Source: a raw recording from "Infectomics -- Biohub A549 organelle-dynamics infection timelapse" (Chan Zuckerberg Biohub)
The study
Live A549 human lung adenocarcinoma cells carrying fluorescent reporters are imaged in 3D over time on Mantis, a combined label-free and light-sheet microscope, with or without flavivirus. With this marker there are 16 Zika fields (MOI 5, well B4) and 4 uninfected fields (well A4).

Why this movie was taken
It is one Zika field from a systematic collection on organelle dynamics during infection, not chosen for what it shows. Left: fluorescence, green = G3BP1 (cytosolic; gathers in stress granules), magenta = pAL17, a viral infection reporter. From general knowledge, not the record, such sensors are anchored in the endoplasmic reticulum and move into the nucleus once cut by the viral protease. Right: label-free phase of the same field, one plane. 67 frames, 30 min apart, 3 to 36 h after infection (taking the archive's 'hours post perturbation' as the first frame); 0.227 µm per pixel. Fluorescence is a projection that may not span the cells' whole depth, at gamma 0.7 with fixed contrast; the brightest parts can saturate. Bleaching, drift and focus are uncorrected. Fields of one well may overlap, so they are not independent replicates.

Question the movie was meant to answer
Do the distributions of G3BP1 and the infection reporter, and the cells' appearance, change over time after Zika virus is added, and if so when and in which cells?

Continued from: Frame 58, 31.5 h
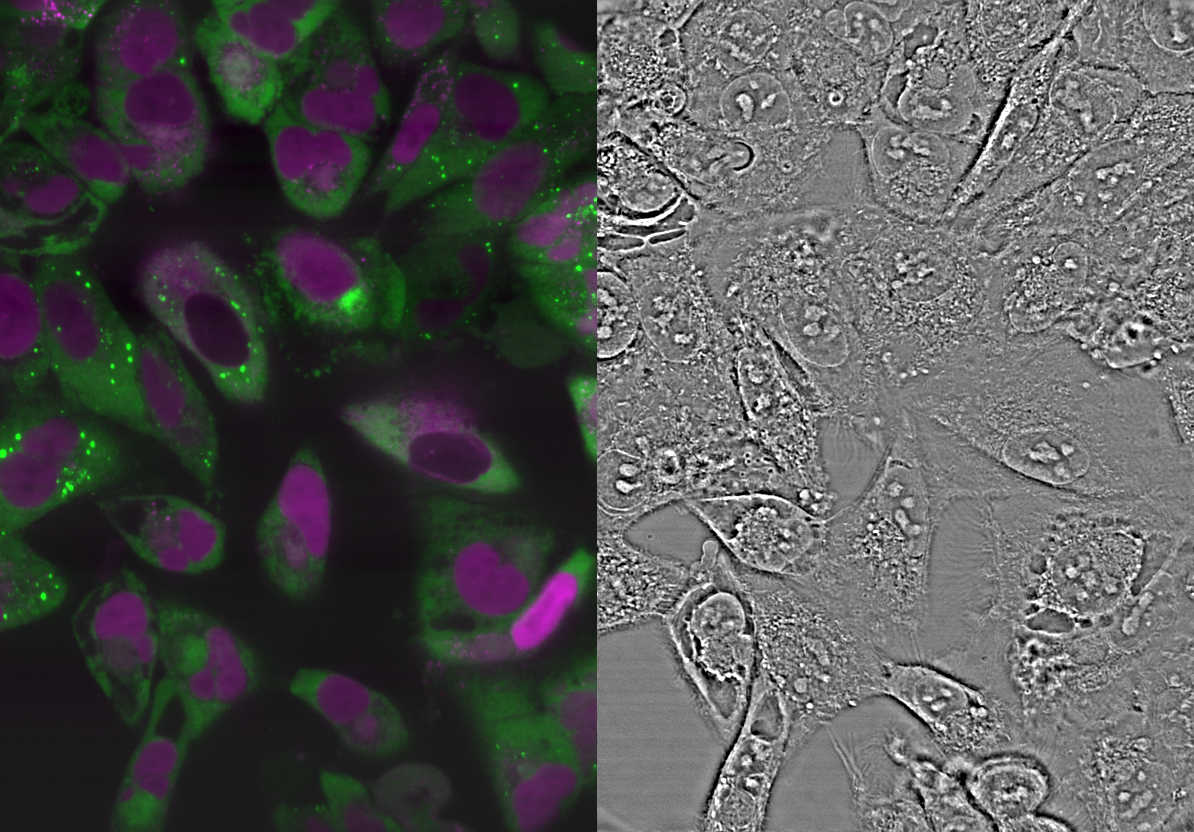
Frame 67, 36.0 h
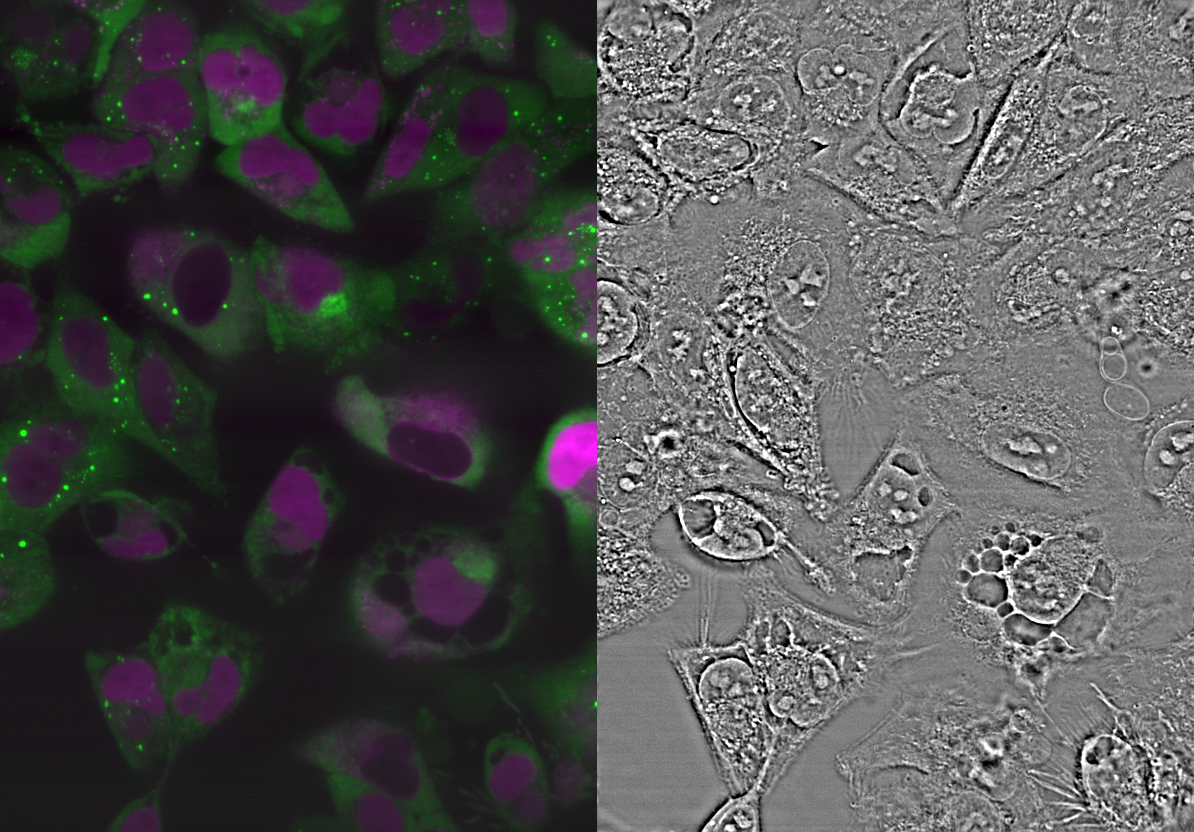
Vacuolation now spreads and becomes severe, mainly among cells with pAL17-rich nuclei. In the right-hand cell, many small G3BP1-free spaces at 32 to 33 h become a few large ones by 36 h, probably by swelling and fusion, and crowd the cytoplasm into thin walls around a rounder nucleus. That nucleus loses about half its pAL17 between 32 and 33 h and regains only part of it by 36 h; leakage from a failing nucleus or a change in sampled depth could explain this. A G3BP1 patch brightens beside it from 34.5 h. The central spindle cell, also pAL17-rich, opens clear spaces from about 34.5 h, and the lower-left pair gains some too. The two dark-nucleus cells remain without large vacuoles, although one has G3BP1 foci. This links vacuolation more closely to likely protease activity than to stress granules, but many pAL17-rich cells are not vacuolated.

The bright, rod-shaped nucleus against the vacuolating cell curves at 34 h, is a thin line at 34.5 h, and its pAL17 is gone by 35 h. Compression, rupture or movement out of the sampled depth could explain this. The G3BP1 body above centre persists but loosens and dims. Two uninfected fields at the same times keep pAL17 mostly out of nuclei and show neither clear foci nor such vacuoles, so Zika is the likely cause.

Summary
A549 cells exposed to Zika moved from a largely normal, dividing state to uneven stress and injury. If pAL17 works like similar sensors, viral protease frees it from the ER to enter nuclei. G3BP1 separately condenses with mRNA when translation initiation stalls. Until about 12 h, G3BP1 stayed mostly diffuse, nuclear pAL17 showed no sustained rise, and several cells completed mitosis; divisions continued to 23 h. Nuclear pAL17 then climbed first in a few cells, by about a third between 12 and 16 h, in more by 19 to 23 h, and was high in most visible nuclei by 36 h. G3BP1 foci came later than the first reporter rise, briefly at 17 h and in more cells by 18 to 18.5 h. Cytoplasmic pAL17 puncta thinned from before the nuclear rise onward, whereas in uninfected fields they persisted. Some cells blebbed apart from 20 to 21 h, the first two after their nuclear pAL17 had begun to rise. Vacuoles opened in one edge cell at 26.5 h, in others from 29 h, and became severe by 36 h. Timing differed greatly between neighbours, as expected if infection advances at different rates, though cell-cycle state or reporter level could contribute.

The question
The movie answers that both distributions and cell appearance change. G3BP1 is diffuse at 3 to 16 h, forms foci in a minority at 18.5 h and in many cells at 36 h. The typical ratio of nuclear to nearby cytoplasmic pAL17 goes from about 0.8 at 6 to 12 h to about 1.2 at 17 h, 1.5 at 23 h and above 2 from 27 h. It stays near 0.7 to 1.1 throughout in two uninfected fields, which also show no clear foci and no large vacuoles to 36 h, although an occasional cell fragments there too. The changes therefore go with Zika exposure rather than imaging. A second Zika field of the same well shows the same sequence, but may not be an independent replicate. Two central cells keep dark nuclei to the end. It still cannot show which cells are infected, as there is no viral stain, and bleaching, focus and sampled depth may affect intensities.

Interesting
1. Stress without a reporter rise. One dark-nucleus cell forms G3BP1 foci at 31.5 h and keeps them at 36 h; in a second Zika field another dark-nucleus cell holds foci from 20.5 to 29 h and has fragmented by 34 h. Such cells may be infected below reporter detection, express little reporter, or be stressed bystanders. The separation is clear, its cause uncertain. Staining for viral RNA, NS3 and phosphorylated eIF2α would distinguish these.

2. Lasting juxtanuclear G3BP1 bodies. One builds above centre from 22 to 23 h, condenses by 27 h and loosens by 36 h. It could be G3BP1 on viral RNA, a long-lived stress granule or an aggregate; published work disagrees on whether G3BP1 gathers at Zika replication sites [PMC6613768, PMC10830107]. Its persistence is clear, its identity a guess. Double-stranded RNA staining and cycloheximide, which usually dissolves stress granules, would test this.

3. The first cell with a sustained reporter rise is the one that vacuolates most. Its nuclear pAL17 climbs from about 13 h, a juxtanuclear patch flattens its nucleus by 16 h, and vacuoles open at 29 h, while many other pAL17-rich cells have none by 36 h. Time since protease onset may set who vacuolates, but one cell is weak evidence. The vacuoles may be paraptosis-like ER swelling or endolysosomal. ER-lumen and LAMP1 markers, compared with protease-inhibited cells, would identify the membrane and test dependence on infection.

